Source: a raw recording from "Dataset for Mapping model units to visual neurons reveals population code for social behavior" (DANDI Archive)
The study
The authors ask how the types of lobula columnar (LC) visual neuron, which carry signals from the optic lobe to the central brain, together encode the sight of a female and guide male Drosophila courtship. They silenced LC types in courting males, modelled the behaviour with a neural network, and imaged calcium in five types (LC6, LC11, LC12, LC15, LC17).

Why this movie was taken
It is one of many recordings of LC responses to visual stimuli. A head-fixed male, 4-7 days old, on an air-supported ball faced a screen on its right showing moving spots and an animated female. One right-hemisphere optic glomerulus, the massed axon terminals of one LC type (not named), is imaged in a single two-photon plane with GCaMP6f, brighter when calcium rises. Left: fluorescence. Right: smoothed rise above each pixel's 25th percentile in this clip, black to white. The clip is 59.7 s from a longer session, 200 frames 0.3 s apart, each averaging 15 raw frames. Sideways motion was corrected, movement in depth and bleaching were not; speckle is photon noise. Stimulus times and scale are not recorded; the picture may be rotated or mirrored. The clip was not chosen for its content.

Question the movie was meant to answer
Does calcium in this glomerulus change during the visual session, and if so when, where and by how much?

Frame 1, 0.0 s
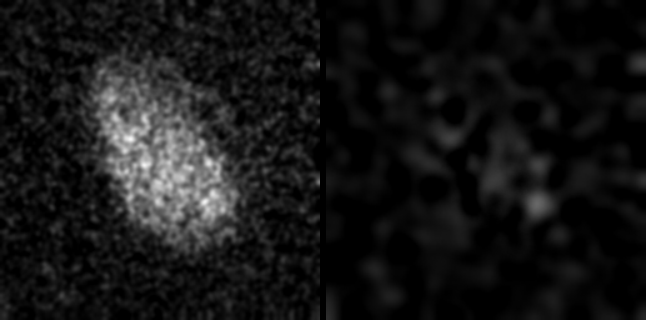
The LC axon terminals packed into this glomerulus are near resting calcium as the clip opens. Each LC neuron of a type spreads its dendrites over a small patch of the lobula, so it samples one part of visual space, and sends an axon to the glomerulus shared by its type. There the axons of most types show little or no retinotopic order under the light microscope (PMC5293491), yet the readout need not be a plain pool: LC6 keeps a coarse map that its target neurons use (PMC7744102), and in many types the synapses onto target neurons are graded by where each cell looks (PMC9849133). When a preferred feature such as a moving spot crosses its patch, the neuron depolarises, voltage-gated channels admit calcium into its terminals, and transmitter is released. GCaMP6f reports that calcium within a fraction of a second but decays more slowly, so separate bouts of input can merge.

Resting GCaMP6f fluorescence outlines the oval, grainy neuropil against dark surroundings; its uneven brightness probably reflects terminal density and indicator level as much as activity. The rise map is almost empty. One small spot toward one end of the glomerulus is modestly above its baseline, nearly twice as strong as any patch outside, perhaps a few active terminals; but photon noise is also larger in bright tissue, so one view cannot decide. The experiment asks whether moving spots or the animated female will drive these terminals together, in part, or not at all.

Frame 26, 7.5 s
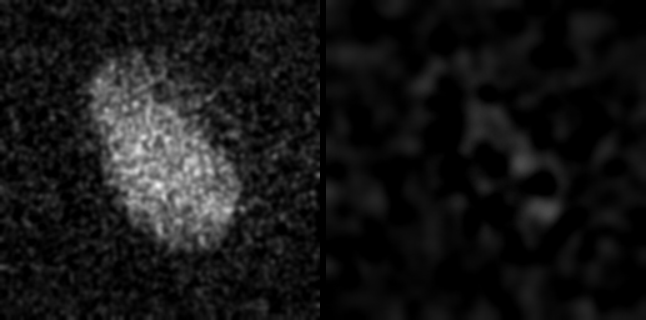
The LC terminals stay near resting calcium through these 7.5 s, with no rise shared across the glomerulus and none that holds in one part of it. The neuropil keeps its brightness and outline. The faint spot at one end at the start is gone by 1.2 s, and later patches of similar strength appear in different places each time, including one near that end again now. Such scattered flicker favours photon noise over a lasting response in a few terminals, as the first note suspected.

A strong volley in many LC neurons would probably lift much of the glomerulus and fade over several hundred milliseconds, so the population was most likely not strongly driven here. Either nothing effective was on the screen, or what was shown did not match this type's preferred feature. Weak or very brief input to a few cells could still be hidden in the noise.

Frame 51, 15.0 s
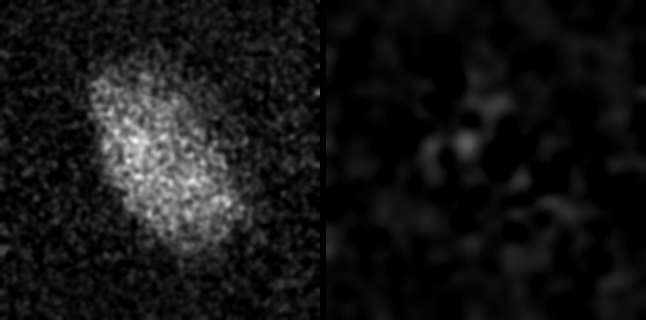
The LC terminals remain near resting calcium, so the glomerulus has now gone 15 s without a shared response. Each faint patch of rise gives way to others elsewhere within about a second. The clearest one now, partway along the glomerulus, was absent at 13.8 s and is no stronger than its predecessors.

The neuropil keeps its outline, but it dims by about 4% from roughly 11 to 14.5 s and then recovers. The dimming is strongest at the narrower end, near 10%, and least in the middle. A slow tilt or depth shift of the brain would do that more readily than a fall in resting calcium, which has no reason to spare the middle.

The patches are somewhat stronger inside the neuropil than outside, which by itself does not show activity: photon noise grows with brightness, so resting GCaMP6f also flickers more than the dark surroundings. A few terminals firing briefly would look much the same.

The quiet probably means that this LC type is receiving little effective drive. Without stimulus times, a blank screen cannot be told from a stimulus these neurons ignore.

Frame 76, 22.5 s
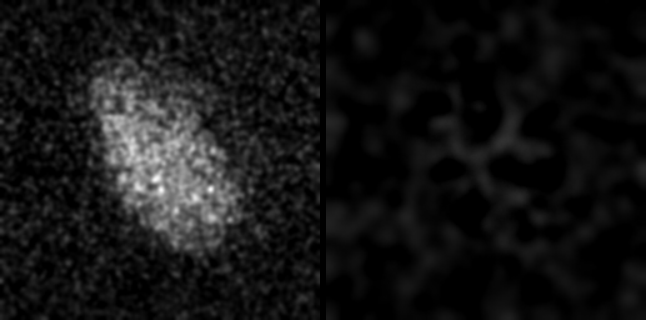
The LC terminals are still near resting calcium, extending the quiet to 22.5 s. The neuropil keeps its oval outline, and no part of the glomerulus holds a rise from one view to the next. The clearest patches, near 18.6 and 20.1 s, are no stronger than earlier ones and do not persist. The rise map is now among its faintest, with only a thin web across the neuropil.

A few grains in the neuropil look bright at this moment, but they have no matching strong patch in the smoothed map, so they are more likely photon noise than calcium-loaded terminals.

The resting level is not perfectly steady: after the dimming at 11 to 14.5 s the glomerulus climbs to about 2% above rest near 18 s and is now slipping a few percent below it. A slow change in calcium, such as arousal might produce, could drift like this. Slow movement of the brain in depth remains more likely, because the previous dip was strongest at one end and weakest in the middle.

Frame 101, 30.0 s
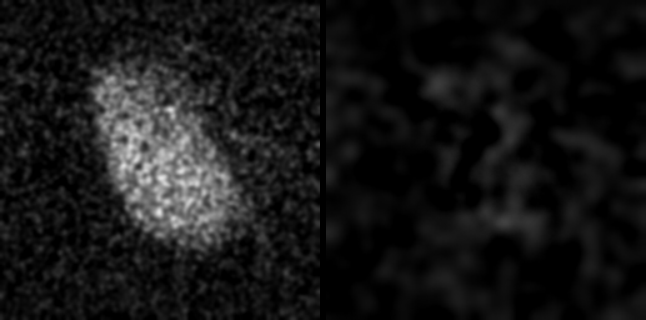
The LC terminals are at or near resting calcium at both ends of this interval, but around 26.4 s the glomerulus shows its broadest faint rise so far. It builds from a slow trough about 6% below rest at 23.7 s, peaks about 8% above rest at 26.4 s, stays near 3% for roughly a second and is gone by 27.6 s. At its peak joined patches span the middle and reach into the broader end; by 28.8 s and now the patches are again small and in other places.

A weak volley in some of the LC neurons could add the peak, since GCaMP6f can rise and mostly decay within a second or so. Any such input probably reached only some terminals, or reached them weakly. But the rise sits on the crest of the slow waxing and waning already seen before this interval, and the trough before it was again deepest at the narrower end, so movement in depth probably supplies part of it. The middle, which these slow swings affect least, does join the peak, which leaves a small real response possible. A recurrence in the same place, or a larger rise, would favour real input.

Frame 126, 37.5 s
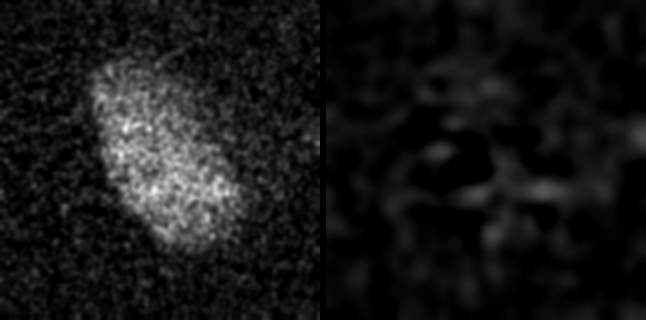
The LC terminals still show no clear shared calcium response, though the rise map is patchier in the second half of this interval. At 33.6 s compact patches appear at one end and along one side of the glomerulus, while the opposite end looks slightly dimmer. Local calcium entry could brighten the patches, but opposite changes at the two ends fit a small tilt or depth shift of the brain better. Both patches have faded by 35.1 s.

A faint, broad rise along the glomerulus at 36.3 s is weaker than a convincing volley and has broken up by now. It only loosely resembles the rise at 26.4 s, so it adds little support for real input then. The brightest patches now lie in a band across the width near one end. A few terminals may be active there, but another patch outside the neuropil is comparably bright, so noise or movement remains at least as likely.

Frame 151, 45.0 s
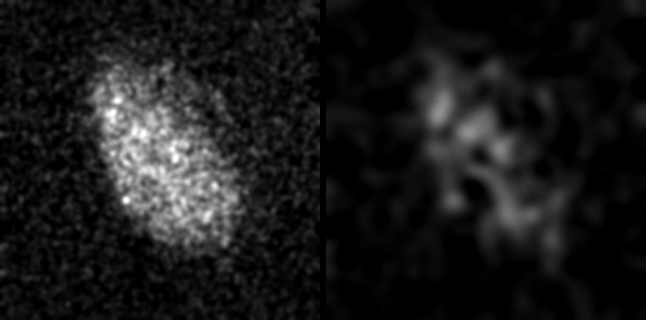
The LC terminals now show their strongest and most widespread rise so far, the first convincing calcium response. Through 44.7 s they stayed within a few percent of rest, with only weak, shifting patches. By 45.0 s the glomerulus as a whole is about 20% above rest, joined patches run along much of it, several clearly brighter than before, and the raw neuropil brightens with them. The surroundings stay dark, which argues against photon noise alone.

Calcium entry into many terminals within 0.3 s would fit a volley in much of the LC population, perhaps as a visual feature crossed several cells' receptive fields. The rise is uneven and one flank joins in little, so at this moment input is probably partial or moderate. Because retinotopy is weak or absent in many LC glomeruli, the pattern need not map a place in visual space.

A depth shift could also brighten the neuropil unevenly, but this rise is far larger than the slow swings of a few percent seen so far and includes the middle, which those swings barely touched. Decay over the next second or so would fit GCaMP6f.

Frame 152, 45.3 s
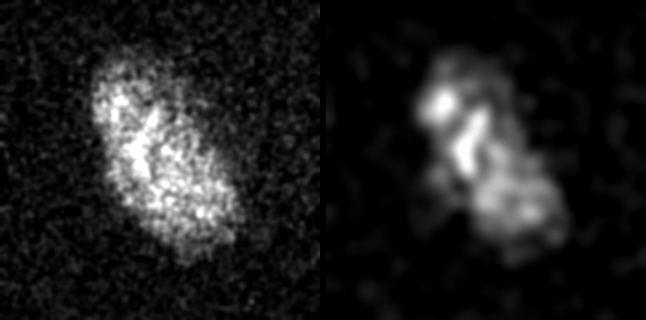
The LC terminals are now responding strongly: within 0.3 s the rise first seen at 45.0 s has more than doubled, from about 20% to 46% above rest over the whole glomerulus, and has grown up to about fourfold in places. Continued growth across consecutive frames makes photon noise very unlikely and suggests that input is still arriving and admitting calcium faster than it is cleared.

The response is uneven. A compact patch near the narrower end and an elongated one in the middle, both close to areas already rising at 45.0 s, are strongest and stand out in the raw neuropil; the broader end rises widely but less. The hot spots are probably terminals or branches of the most strongly driven LC neurons, with weaker calcium entry in others.

One flank rises little and so looks dimmer beside the bright core, but no part of the glomerulus falls below its resting level, as a sideways tilt or depth shift would tend to cause. The dark surroundings dim slightly and evenly at this moment. That is probably less stray light from the screen, which would hint that a darker scene accompanies the volley, though stimulus times are not recorded.

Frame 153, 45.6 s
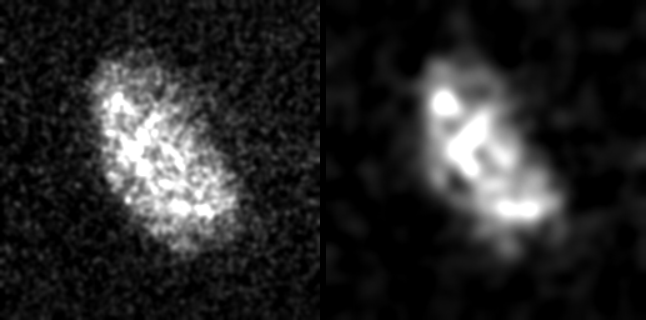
Calcium is still climbing in the LC terminals 0.6 s after the first convincing rise, and the glomerulus as a whole is now about 60% above rest. The two strongest sites at 45.3 s, the compact patch near one end and the elongated one in the middle, persist and intensify to the top of the display range. The opposite end, which had risen only broadly, now has a strong bar near its earlier faint peak, with bright grains to match in the raw neuropil. About nine tenths of the glomerulus is now clearly above its resting flicker, though unevenly.

This probably means that LC neurons already responding are still being driven while others join or catch up, as when a feature moves across neighbouring receptive fields. Slow GCaMP6f kinetics could also let the signal lag behind a shorter burst of input. The order of the sites need not trace the stimulus path, since axonal retinotopy is weak in many LC types.

The weakly responding flank has risen too, and the surroundings have returned to their usual level. Hot spots that hold their places and strengthen, with nothing falling below rest, make movement a poor explanation for the response, though it may still alter the fine pattern.

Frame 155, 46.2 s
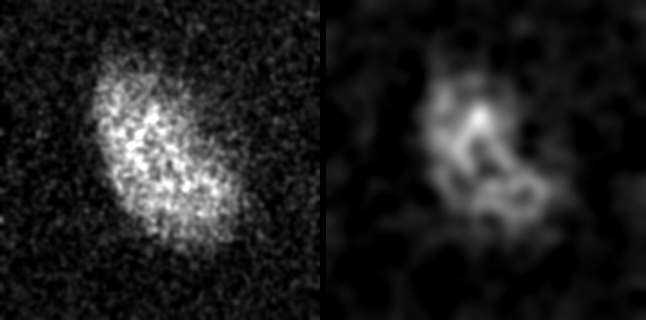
Calcium in the LC terminals is now falling, so the response peaked near 45.6 s, about 0.6 s after its first convincing rise. The glomerulus drops from about 60% above rest to 50% at 45.9 s and 35% now. The strong bar at the far end has fallen by nearly half at 45.9 s, and the compact patch at the other end is down to about half its peak by 46.2 s. The middle stays strong longest, and one spot there is still the brightest. Most of the neuropil remains above baseline.

Input has probably weakened or stopped, so calcium channels close while pumps and exchangers clear the terminals; GCaMP6f's slower unbinding would leave this residual glow. The middle may have received stronger or later input.

A rise and fall lasting about a second fits a brief volley, as from a passing feature. None of these falls is too fast for the indicator: the related jGCaMP7f halves in about 0.28 s in fly L2 visual neurons (PMC10060165), and here the first halving of the whole signal takes more than 0.6 s. The slow start of the decline suggests that some input continued past the peak.

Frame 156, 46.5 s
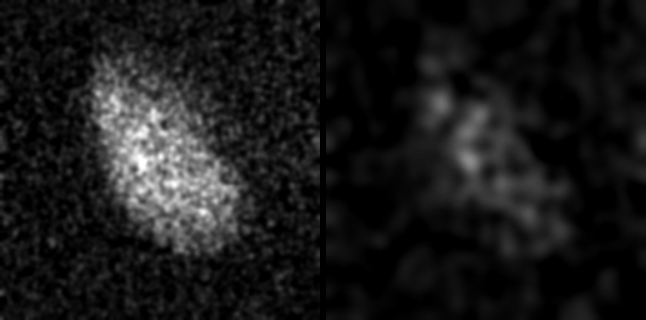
The LC terminals lose more than half of their remaining calcium signal within 0.3 s, from about 35% to 14% above rest, so the response is nearly over about 1.5 s after its first convincing rise. The spot in the middle that was brightest at 46.2 s has faded to less than half. A weaker strip remains just beside it, with bright grains to match in the raw neuropil, along with a small patch near the narrower end, where the compact hot spot had been, and a faint web toward the other.

Drive to these neurons has probably stopped, leaving pumps and exchangers to clear the terminals. Residual calcium in the middle would fit stronger or later input there, as suggested at 46.2 s; the patch near the narrower end shows that those terminals are clearing at much the same pace.

A halving in roughly 0.2 s is about as fast as an indicator of this kind can follow, so input must have ended abruptly. A little movement could exaggerate the step, but no site has dropped clearly below rest and the remaining glow keeps the same layout as the peak, so nothing here requires it.

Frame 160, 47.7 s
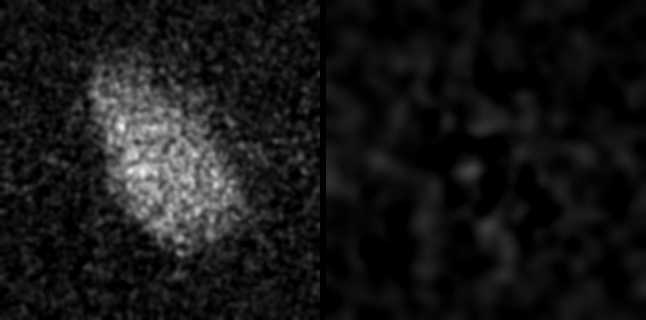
Calcium in the LC terminals has returned to about rest, ending the response some 2 to 2.5 s after its first convincing rise. The glomerulus passes through about 7%, 4% and 1% above rest at 46.8, 47.1 and 47.4 s. The strip left in the middle at 46.5 s has largely broken up by 46.8 s, when weak patches still link parts of the neuropil. These thin out, leaving one small faint spot in the middle now, no stronger than the flicker seen before the response. The raw neuropil has dimmed with them.

The weak tail halves about every 0.3 s, only a little slower than the drop before it, and fits pumps and exchangers clearing the last calcium while GCaMP6f unbinds. No new rise interrupts it, so the LC neurons were probably not driven strongly again.

Returning to rest makes a lasting shift in depth unlikely, but a brief movement that reversed could still have added something to the peak. Another volley with the same sites and a similar time course would strengthen the case for real neural drive.

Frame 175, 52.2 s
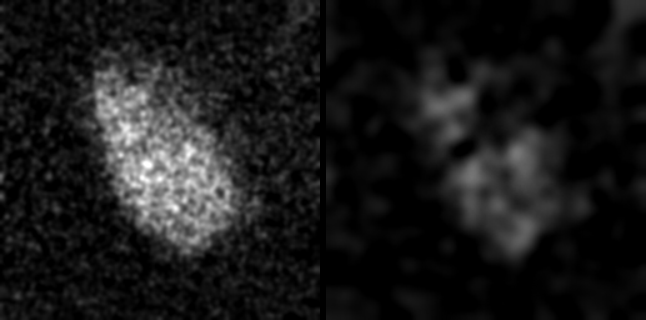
The LC terminals are beginning a second calcium response, after several seconds near rest, and it starts locally. Only weak, shifting patches appear through 50.4 s. From 51.0 to 51.6 s a compact patch near one flank holds its place, strongest at 51.3 s, when it is well above any flicker seen in the quiet period while the glomerulus as a whole is only about 5% above rest. By 51.9 s the rise begins to spread, and by 52.2 s it covers much of the broader half of the glomerulus and part of the other, about 18% above rest overall, and the neuropil brightens with it.

This fits calcium entering a few terminals first, for the better part of a second, then many within about 0.6 s, as visual input recruits more LC neurons. The flank patch lay outside the strongest sites of the first response, so a different subset of cells may be leading.

Faint tissue well outside the glomerulus also brightens, so a depth shift could contribute to the broad rise, though it would not single out one patch beforehand. The rest of the surroundings has been slightly darker since about 51 s, which could be less stray light from the screen.

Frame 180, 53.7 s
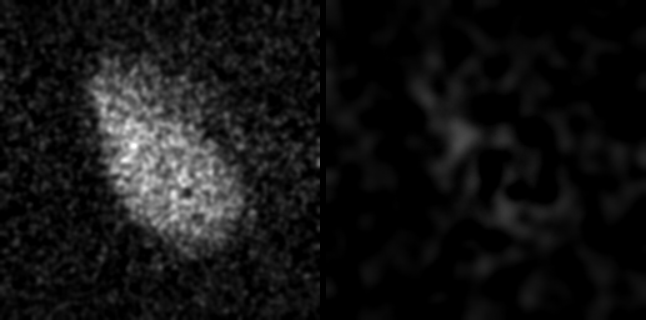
The LC terminals hold a second, weaker calcium rise for about 1.5 s, then return almost to rest by 53.7 s. It spread from 51.9 s and was at its full size at 52.2 s, about 18% above rest; it dips to about 12% at 52.8 s, recovers to 16% at 53.1 s, and never approaches the 60% of the first response.

Activity is somewhat stronger in the broader half of the glomerulus. The flank patch that led the rise brightens again at 52.5 s and keeps a weaker signal until 53.1 s, while the brightest site moves along that flank at 52.8 s and then into the interior by 53.1 s. Modest or intermittent drive to a subset of LC neurons would fit.

The layout is not a faint copy of the first response: the compact site near the narrower end and the elongated middle site that led then stay weak, and the two patterns are, if anything, opposed. Different LC neurons were probably driven, as when a feature falls in another part of visual space. Movement could also change the layout, but the tissue outside the glomerulus that brightened at 52.2 s has faded by 53.1 s while the neuropil is still raised, so a depth shift is not the whole explanation.

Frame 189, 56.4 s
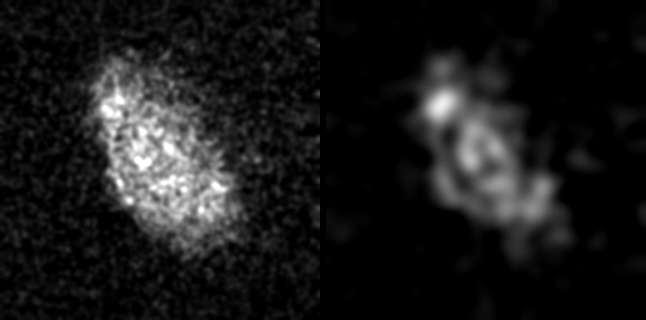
The LC terminals are producing a third calcium response, much stronger than the second and closer to the first. They stayed near rest through 56.1 s, apart from a small broad rise of about 10% at 54.9 s that had faded by 55.5 s and so was probably not the start. Within the next 0.3 s calcium climbs from about 6% to 35% above rest, through most of the glomerulus. The strongest site is a compact patch near the narrower end, with connected bands through the middle and toward the broader end, and bright clusters match them in the raw neuropil.

Such abrupt calcium entry fits many LC neurons being driven together, some more strongly. The layout closely repeats the first response, compact site included, and not the second, so many of the same terminals are probably recruited again.

The surroundings darken evenly on all sides as the response begins, more than at 45.3 s. That is what less stray light from the screen would do, and brain tissue moving out of the plane would not be expected to darken every side equally. It hints at a darker scene, perhaps a large or near dark object, arriving with the volley, though the stimulus record is needed to confirm it.

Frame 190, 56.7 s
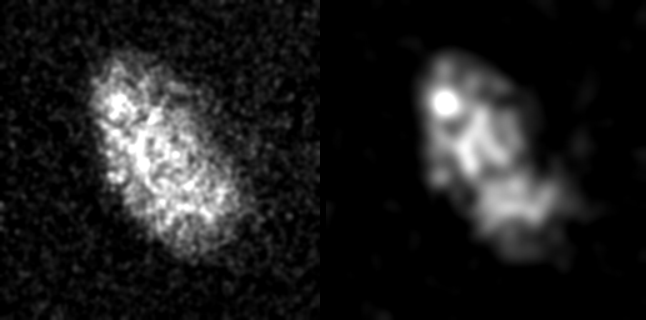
Calcium is still climbing in the LC terminals, so the third response is growing at sites it had already engaged and is now about 50% above rest overall. The compact patch near the narrower end holds its place and intensifies to the top of the display range, the bands through the middle brighten and join, and the rise toward the broader end fills in, with bright grains to match in the raw neuropil. The second response lacked this strong growth across the glomerulus.

Input is probably still opening calcium channels faster than the terminals clear the ion, although GCaMP6f's lag could prolong the climb after a shorter burst. The compact site, also the strongest near this end in the first response, probably holds terminals that this kind of drive recruits reliably.

A narrow strip on one flank, raised at 56.4 s, is weaker now, which noise could explain; nowhere does the glomerulus fall below its resting level. The surroundings remain darker than usual on all sides, so the scene on the screen has probably not yet changed back. Movement could still distort local amplitudes, but it is not needed to explain the growth.

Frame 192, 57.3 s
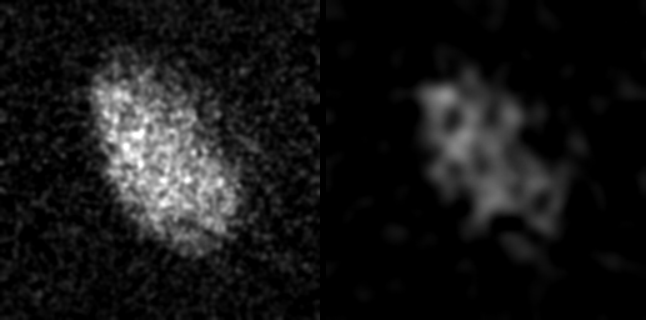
Calcium in the LC terminals is now falling, so the third response peaked near 56.7 s, within 0.6 s of its abrupt onset. The glomerulus drops from about 50% above rest to 40% at 57.0 s and 24% now. The compact site near the narrower end, strongest at the peak, is down by about a quarter at 57.0 s, while the bent band through the middle still holds and becomes the brightest site. By 57.3 s both have dropped to a similar, moderate level, the broader end has fallen further, and a low, patchy rise remains across most of the glomerulus.

Drive to these neurons has probably weakened or stopped, leaving pumps and exchangers to clear the terminals while GCaMP6f unbinds. Halving in about 0.6 s is well within what the indicator can follow, so movement need not be invoked.

In the first response, too, the compact patch began to fade before the middle. The difference is about one frame in each case, and the two sites are now level, so it is only a weak sign of later or longer input to some terminals.

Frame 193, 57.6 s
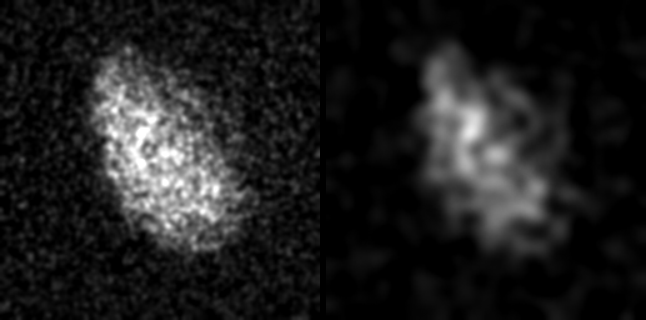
Calcium in the LC terminals is rising again before the third response has cleared, from about 24% to 35% above rest in 0.3 s. A band in the middle, on the narrower end's side, brightens about twofold and becomes the strongest site. A smaller interior spot joins it, part of the broader end more than doubles, and bright grains in the raw neuropil match the band; the compact site near the narrower end gains little.

Residual calcium cannot rebound by clearance alone, so a second bout of input has probably reached many of these LC neurons, adding to what GCaMP6f still reported from the first. My reading at 57.3 s that drive had weakened or stopped now needs a limit: it probably only paused.

The surroundings, evenly darker since 56.4 s, brighten back toward their usual level in this same step. If that is stray light from the screen, the scene has just become brighter, and its change, or an object leaving, may have triggered the second bout. The rebound is several times larger than the added stray light. Movement in depth is less likely, because the sites gaining are ones already active and none of the glomerulus drops below rest.

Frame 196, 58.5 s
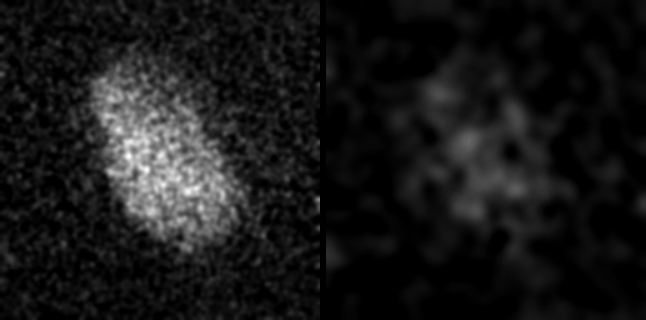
The LC terminals complete a second peak within the third response and then fall to about a quarter of it. From 57.6 to 57.9 s, calcium climbs further, to about 46% above rest: the middle band reaches the top of the display range, the compact patch near the narrower end brightens again where the 56.7 s hot spot lay, and the broader end fills in, with bright grains to match in the raw neuropil. Growth over consecutive frames supports the renewed input suggested at 57.6 s, and the layout closely matches the first peak, so much the same terminals were probably driven again.

By 58.2 s these sites keep their places but fall to a moderate level, about 28% overall, the middle staying brightest, as in earlier decays. By 58.5 s only a faint web remains, some 13% above rest. Drive has probably stopped, letting pumps and exchangers clear the calcium.

The signal halves in 0.3 to 0.4 s, as fast as in the first response and within reach of an indicator of this kind, so movement need not be invoked. Two peaks about 1.2 s apart could reflect a feature passing twice, or separate responses as the scene darkened and then brightened; stimulus timing is unknown.

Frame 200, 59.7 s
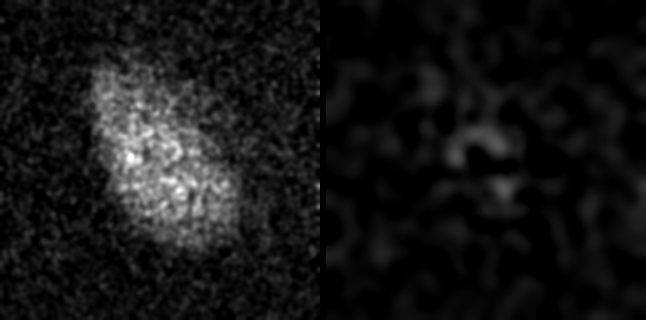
The LC terminals finish clearing calcium and end the clip at rest. The faint web left at 58.5 s thins to about 8% above rest by 58.8 s and is gone by 59.1 s, leaving isolated patches, a tail that fits pumps and exchangers removing the last calcium while GCaMP6f unbinds. After that, weak patches change place from frame to frame. A thin arc and a spot in the middle now match bright grains in the raw neuropil, but they are new in this frame and about as weak as earlier flicker, so noise explains them at least as well as fresh input to a few terminals.

This glomerulus was quiet for nearly 45 s, apart from slow swings of a few percent, then showed two strong episodes, peaking about 60% and 50% above rest, the later one double-peaked, with a weaker one of about 18% between. The strong peaks lit much the same sites and the weak one lit others, which fits intermittent drive to different sets of LC neurons. Even dimming of the surroundings during the strong episodes hints at changes on the screen, but without stimulus times a visual cause is unproven.

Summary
LC neurons each sample a small patch of visual space and send axons to a glomerulus shared by their type, where axonal retinotopy is usually weak but downstream neurons can still read some spatial information. Depolarisation lets calcium into their terminals, triggering transmitter release and brightening GCaMP6f. The terminals stayed within a few percent of rest for nearly 45 s. Slow swings about 9 s apart, strongest at the narrower end, were probably movement in depth, and one doubtful broad rise of 8% came at 26.4 s. Calcium then rose through most of the glomerulus from 45.0 s, peaked about 60% above rest at 45.6 s and returned to rest by about 47.5 s. A second rise began in one flank patch at 51.0 s, spread by 52.2 s to about 18%, and ended by 53.7 s. A third began abruptly at 56.4 s, peaked near 50% at 56.7 s, fell to 24%, peaked again near 46% at 57.9 s and reached rest by 59.1 s. Growth at fixed sites, with no part of the glomerulus falling below rest during the strong peaks, fits volleys in many LC neurons followed by calcium clearance better than movement.

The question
The movie answers it largely. Calcium very probably changes, in two strong episodes (45.0 to about 47.4 s and 56.4 to about 58.8 s) with a weaker one between (about 51 to 53.4 s). The strong rises cover about nine tenths of the glomerulus unevenly, with peaks near the narrower end and in the middle. The best evidence is the growth over 45.0–45.6, 56.4–56.7 and 57.6–57.9 s, with 0.0, 37.5 and 59.7 s near rest. Averaged over the glomerulus and relative to resting fluorescence, the rises reach about 60%, 18%, 50% and 46%. The rise map hits its display ceiling in places at 45.3–45.9, 56.7 and 57.9 s, so it understates the local peaks, and the percentages are not calcium concentrations. The movie cannot prove that visual stimuli caused the responses.

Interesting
1. The dark surroundings dim evenly at 45.3 s, slightly from about 51 s, and most at 56.4–57.3 s, recovering as the second peak of the third episode begins. This is probably less stray light from the screen, since every side dims equally. If so, responses accompany a darkening scene, and the last peak its brightening. Confidence is high that the dimming is real, moderate for its source and low for cause. Arousal or walking could also explain why responses cluster in the last 15 s. Align calcium with stimulus and ball records.

2. The three strong peaks light nearly the same pattern, including a compact site near the narrower end, whereas the second response lights a different one, led by a flank patch. Different stimulus positions or features may have driven different LC neurons, which would mean that some spatial order survives among the terminals. Confidence is high in the repetition, moderate in the different pattern, low in its meaning. Map receptive fields with spots at different positions while imaging a volume with a calcium-independent marker.

3. The third response has two peaks 1.2 s apart. A feature passing twice, or separate responses to its arrival and departure, could explain this. Confidence is high for the double peak and low for its cause. In the strong episodes the middle outlasts the narrower end by only about a frame, a weak effect. Present single and paired sweeps and light steps at varied intervals, with faster imaging.

